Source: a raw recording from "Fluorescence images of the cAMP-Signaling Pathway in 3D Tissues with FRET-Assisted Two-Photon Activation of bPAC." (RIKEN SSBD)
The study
The authors fuse the light-activated adenylyl cyclase bPAC to mTFP1, a two-photon antenna that passes energy to bPAC by FRET (2pabPAC), to aim cAMP production at chosen cells in 3D tissue. PKA activity is read with the FRET sensor Booster-PKA in MDCK cysts and mouse liver.

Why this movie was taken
It is one of several control recordings of live MDCK cysts carrying the sensor but no 2pabPAC, for comparison with cysts that have it. Left: sensor brightness (grey). Right: smoothed acceptor/donor ratio over the baseline median, blue (0.80) through cyan, green and yellow to red (1.35 or more); higher is read as more PKA activity. Two-photon imaging at 1040 nm, mean of 5 central planes 2 µm apart, 0.166 µm/pixel. Frames are 20 s apart within runs: 5 baseline (0-80 s), 20 after local two-photon stimulation of 3 cells (143-523 s), 10 after whole-field one-photon light (572-752 s). One black frame marks each pause, when light was presumably given; exact times, doses and targets are unknown. Motion and bleaching are uncorrected, so bleaching can shift the ratio slowly.

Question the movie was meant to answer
Without 2pabPAC, does the PKA sensor ratio change after local two-photon or whole-field light, and if so, when and where?

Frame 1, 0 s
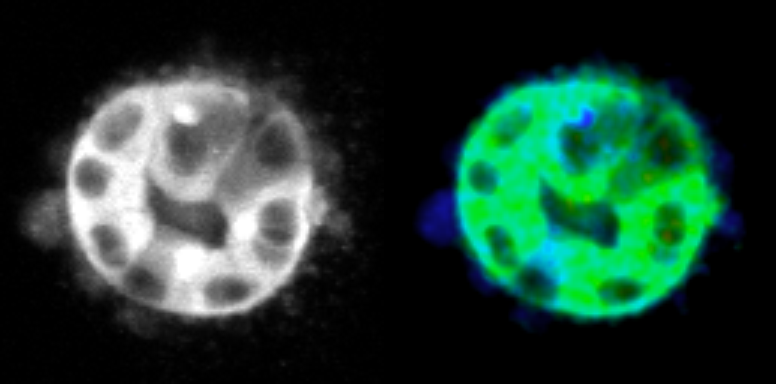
The MDCK cells form an epithelial cyst, one layer around a small, irregular lumen, with basal surfaces facing the matrix and apical surfaces facing inward. Each cell carries Booster-PKA. In this sensor family, PKA phosphorylates a substrate segment that then binds a phosphopeptide-binding domain, bringing donor and acceptor closer; phosphatases reverse this. The sensor fills the cytoplasm but is weak in the oval nuclei, consistent with the nuclear export signal suggested by "NES" in the file name, so the readout is mainly cytosolic PKA.

Normally, receptors acting through Gs raise cAMP via adenylyl cyclases, cAMP frees PKA catalytic subunits, and phosphodiesterases degrade it. In MDCK cysts, cAMP is known to promote fluid secretion into the lumen through CFTR (PMC3594167). These cells lack 2pabPAC, so the experiment asks whether light alone, through heating, damage or sensor photophysics, can mimic PKA activation.

Before stimulation, the cells sit close to their baseline ratio, with no cell standing out as strongly activated. The right-flank cells read about 2-3% above the left flank, and a dimmer cell in the lower left reads about 4% below it. Two neighbouring cells on the upper side are also dimmer, probably expressing less sensor, yet their ratio is broadly similar. Speckles over nuclei and lumen are likely low-signal noise. A bright inclusion in one upper cell, perhaps aggregated or lysosomal sensor, reads only slightly below the surrounding cytoplasm; the lowest ratio lies along one edge of it, about 2 µm from its centre, so a small offset between the two channels is as likely as a real difference there. It is poor evidence for local PKA inhibition.

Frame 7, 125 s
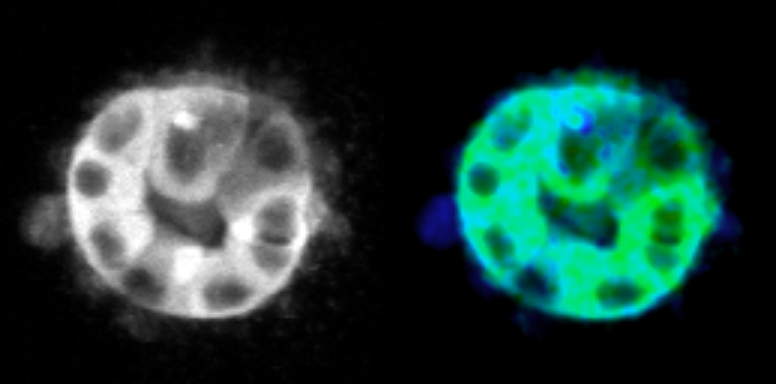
The MDCK cells show no PKA activation in this first frame after the pause in which local two-photon light was presumably given. Their cytosolic sensor ratio is instead slightly lower across most of the cyst, about 3% below its level at 0 s, and no group of three cells rises above its neighbours. The fall was already under way during the baseline and continues without an obvious step across the pause, so the light probably did not start it.

A likely explanation is repeated imaging: in Booster-PKA, which pairs mKOκ with mKate2 (PMC11496778), faster loss of the acceptor would lower the ratio without any change in phosphorylation. A slow fall in basal PKA activity, with phosphatases outpacing the kinase, cannot be excluded. Cells on the right flank keep a somewhat higher ratio, but they had it before stimulation.

The epithelium and lumen keep their form, with no blebbing or cell loss to suggest acute photodamage. The silence is already informative: in a companion cyst that carries 2pabPAC, the three lit cells stand almost 20% higher in the first frame after the same pause, because cAMP and substrate phosphorylation build up within it. Only a slower, indirect response remains to be looked for.

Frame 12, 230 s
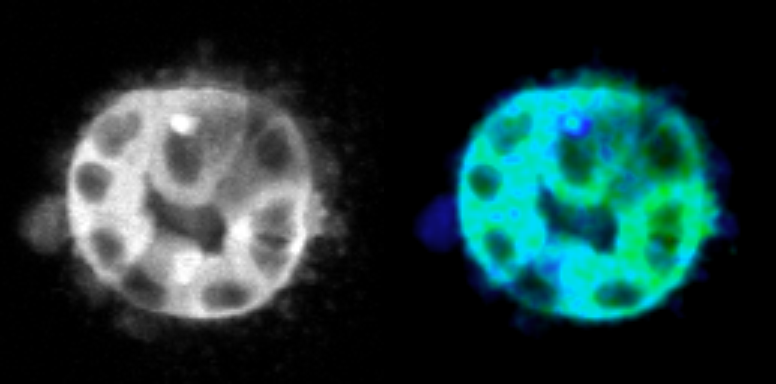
The MDCK cells still show no PKA activation about 100 s into the post-stimulation run, and no slower, indirect response has appeared. In a companion cyst carrying 2pabPAC, PKA activity in the lit cells is highest in the first frame after the pause and has lost about half of its rise by this point, as phosphodiesterases and phosphatases reverse it. The window in which an enzyme-like response should show has therefore mostly passed here, which suggests that local light alone does not engage the pathway.

Instead, the cytosolic ratio keeps slipping gradually in nearly all cells, most clearly along the left flank and the lower wall. The sensor also dims at close to 4% per 100 s, which favours bleaching with faster acceptor loss, although falling basal PKA activity remains possible. The right-flank cells decline too but stay highest, preserving their earlier difference. That could reflect higher basal PKA activity or uneven bleaching and optics; this movie cannot separate them.

The epithelium keeps its nuclei, cell borders and lumen, so there is no sign of delayed photodamage or of rapid luminal swelling.

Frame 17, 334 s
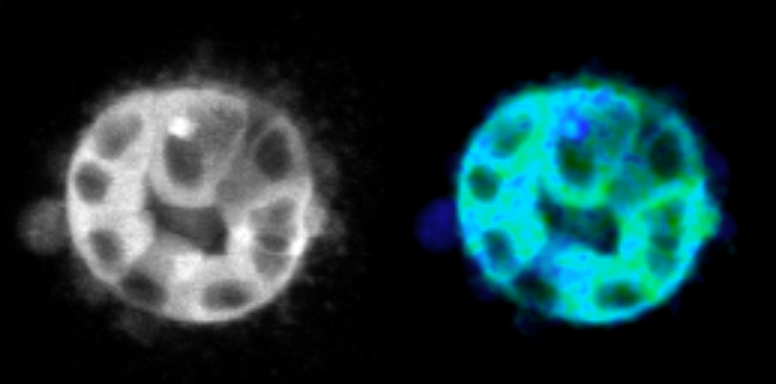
The MDCK cells still show no PKA activation about 200 s into the post-stimulation run: no cell or group of three rises, and no wave spreads between neighbours. MDCK monolayers can show such waves when one cell releases prostaglandin E2, which raises cAMP and PKA activity in its neighbours for several minutes (PMC10945702); nothing like that is visible here. This makes a slow, light-triggered cAMP response in cells lacking 2pabPAC less likely still.

The cytosolic ratio instead edges lower, by about 1.5% since 230 s, with flicker between frames but no step. Right and left flanks fall together, apart from flicker, and the right-flank cells stay about 3% higher. Equal proportional bleaching would preserve such a difference, as would a basal PKA level that falls everywhere, so the shared decline does not tell them apart.

The border between the paired right-flank nuclei becomes clearer, and the upper cell's outline sharpens, probably through small movements or focal drift. The lumen stays about the same size, giving no sign of the fluid secretion that cAMP can drive, although that may take longer.

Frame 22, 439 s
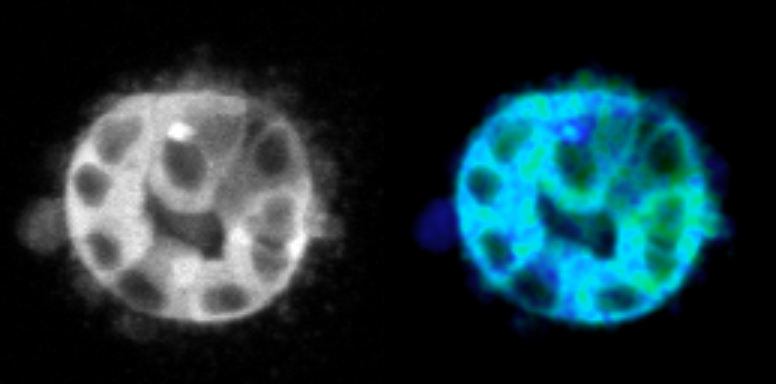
The MDCK cells still show no PKA activation 300 s into the post-stimulation run. No cell or cluster rises, and the cytosolic ratio sinks a little further, most clearly in the left-flank cells and the lower wall. A fall this gradual and widespread, without a focus or spread between neighbours, still fits faster acceptor bleaching better than a signalling event, though a slow loss of basal PKA activity remains possible.

The right-flank cells and the apical rim of the upper cell bulging into the lumen decline too but stay slightly higher.

The upper cells' borders shift slightly and a brighter strip of cytoplasm appears along their basal edge, probably from small cell movements or focal drift. The same probably explains a spot of cytoplasm at the basal end of the border between the paired right-flank nuclei, which grows brighter relative to its surroundings while its ratio stays unremarkable. The lumen's outline changes slightly but it does not clearly enlarge, giving no evidence of cAMP-driven secretion.

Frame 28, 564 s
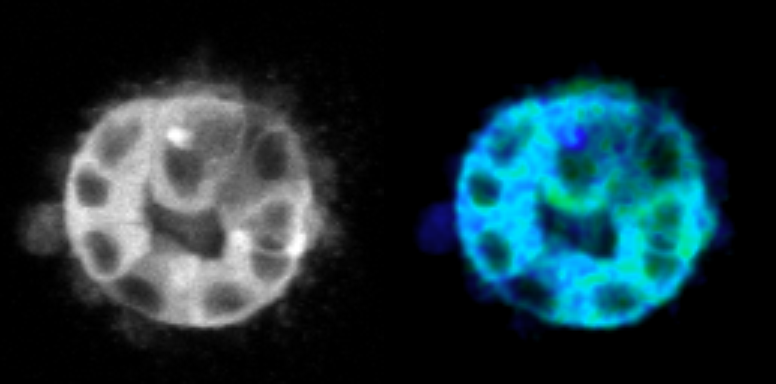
The MDCK cells show no PKA activation in this first frame after the second pause, when whole-field one-photon light was presumably given. Light reaching every cell would be expected to raise PKA activity throughout the cyst if it engaged the pathway, yet the cytosolic ratio stays within about 0.5% of its level just before the pause. In a companion cyst carrying 2pabPAC, every cell is about 20% higher in the equivalent frame, so a response driven by the enzyme would already be visible; only a slower, indirect one is left open. Sensor brightness makes no step either, so this light did not strongly bleach the sensor or one fluorophore over the other.

The local-light run ended with no late rise in any cell or group, and the fall in ratio has slowed while the sensor goes on dimming at much the same pace. The apical rim of the upper cell looks slightly higher now, but it flickered similarly at 460 s, so this is not a convincing response.

The upper cells' basal strip dims and their nuclear outlines change as the cyst shifts slightly, probably moving the optical section. The epithelium and lumen remain intact, with no sign of acute photodamage.

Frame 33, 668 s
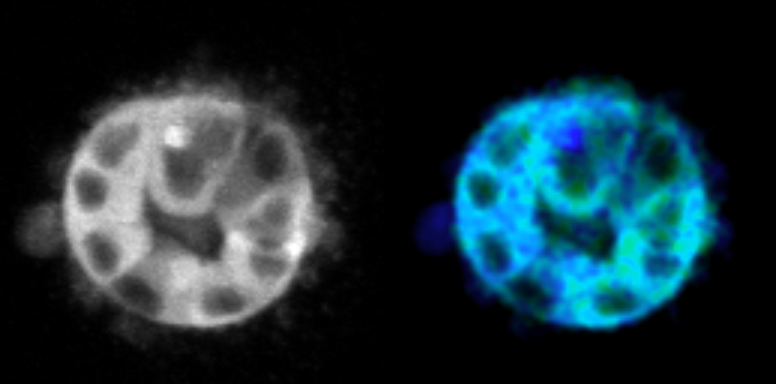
The MDCK cells still show no PKA activation about 100 s after the whole-field light was presumably given, and no slower, indirect response has appeared. All the cells should have been lit, yet none rises and the ratio does not increase across the cyst. This suggests that whole-field light, like local light, does not raise cAMP enough to engage PKA without 2pabPAC. The movie does not test whether these cells can respond to cAMP, so the silence is informative only beside cysts that carry the enzyme.

The cytosolic ratio instead edges down by about 1%, with flicker. The right flank and the apical rim of the upper cell seem to drop most, but mainly because both flickered high at 564 s; within a frame or two they had settled. The sensor keeps dimming at about 3% per 100 s, so bleaching continues, yet the ratio now falls at less than half its earlier rate. Acceptor bleaching alone would be expected to keep the two in step, so a basal PKA level that has nearly settled, or another slow change in the sensor, may have contributed to the earlier fall.

The border between the upper cell and its dimmer neighbour sharpens, probably through small movements or focal drift. The lumen changes outline slightly without clear swelling, and no cell blebs or detaches.

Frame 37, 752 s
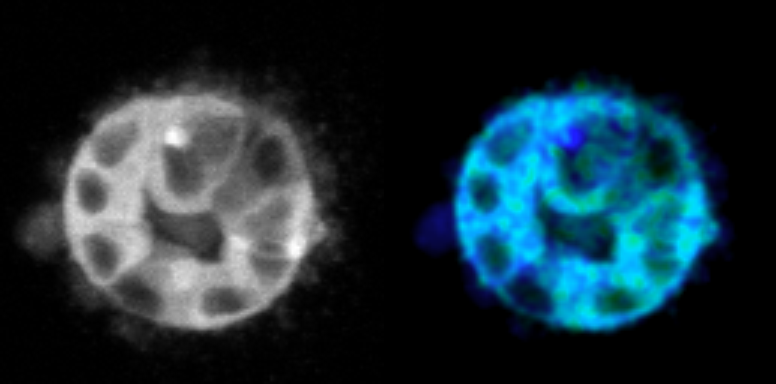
The MDCK cells end the recording, about 200 s after whole-field light was presumably given, without any sign of PKA activation. The cytosolic ratio flickers between frames around a level within about 0.5% of that at 668 s. The apical rim of the upper cell dipped and recovered along the way, and no cell holds a rise. The sensor still dims by about 2-3% over this interval, so bleaching goes on although the ratio hardly moves. That mismatch argues against acceptor bleaching as the whole cause of the earlier decline, without showing that basal PKA activity fell.

Across both runs, light alone produced no visible focal, spreading or cyst-wide response. A PKA rise in cysts carrying 2pabPAC could therefore be attributed more confidently to cAMP made by the enzyme, provided the light doses match. Brief responses during the unrecorded pauses, or ones smaller than the flicker (about 3-4% at the scale of a cell), would be missed.

The right-flank nuclei change outline, and a small basal projection there becomes clearer, probably through small movements or focal drift. The epithelium stays intact and the lumen does not clearly swell.

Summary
In this MDCK cyst, a single epithelial layer surrounds a small lumen, and cytosolic Booster-PKA reports the balance between PKA phosphorylation and phosphatase activity. Normally cAMP releases active PKA; without 2pabPAC, these cells lack the light-driven cAMP source under test.

The cytosolic ratio starts near baseline at 0 s and is already falling before the first pause. After local light it keeps falling through 230 and 439 s, with no rising cell, cluster or wave. It shows no step after whole-field light at 564 s and ends about 10% below its start at 752 s. The fall slows throughout, from about 3% to under 1% per 100 s. The right-flank cells stay about 3% above the left flank from the first frame to the last.

Sensor brightness also declines, by about a quarter, so bleaching surely occurs and faster acceptor loss probably contributes to the fall. It may not be the whole cause: dimming goes on at about 3% per 100 s after the ratio has nearly levelled, and other control cysts lose quite different amounts of ratio for similar dimming. Decreasing basal PKA activity, another change in the sensor or a shifting optical section could add to it. The epithelium stays intact and the lumen does not clearly swell.

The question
The PKA sensor ratio changes, but not in a way that follows the light. It drifts down across the cyst from the baseline onward, and no sustained rise follows local light (125, 230, 334 and 439 s) or whole-field light (564, 668 and 752 s). In a companion cyst with 2pabPAC, the same sensor rises almost 20% in three cells after local light and about 20% in every cell after whole-field light, each time already in the first frame after the pause, and fades over the next few minutes.

The movie answers partly. It clearly argues against a large, lasting PKA response to light alone in this cyst. It cannot exclude responses confined to the pauses, or rises of less than about 3-4% hidden by flicker and the downward drift. The targeted cells and doses are unknown, this is one cyst, and no cAMP-raising drug shows that its own sensor can respond.

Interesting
First, the right-flank cells stay above the left flank in ratio from the first frame, by a nearly constant 2-3%. They could have higher basal PKA activity, but uneven optics is equally plausible; confidence is low. A PKA inhibitor, a phosphorylation-dead sensor and rotating the cyst would separate these.

Second, the bright inclusion in the upper cell begins only about 3% below the rest of the cyst, with the lowest ratio along one edge, and the low ratio covers it by the end, at about 5% below. It may be sensor aggregated or held in a lysosome, where the two fluorophores mature or bleach differently, and a small channel offset could explain the edge. I am moderately confident that it is not local PKA inhibition. Lysosomal staining and the phosphorylation-dead sensor would test this.

Third, the paired right-flank nuclei become separated by a clearer border, and a spot at its basal end brightens gradually relative to the cyst through the whole movie. They could be recent daughter cells whose contact is remodelling, but the cyst also drifts by about 2 µm in the plane, and drift in focus could reveal the same border. Confidence is low, since no division was seen; full z-stacks with membrane and nuclear markers, started earlier, would decide.

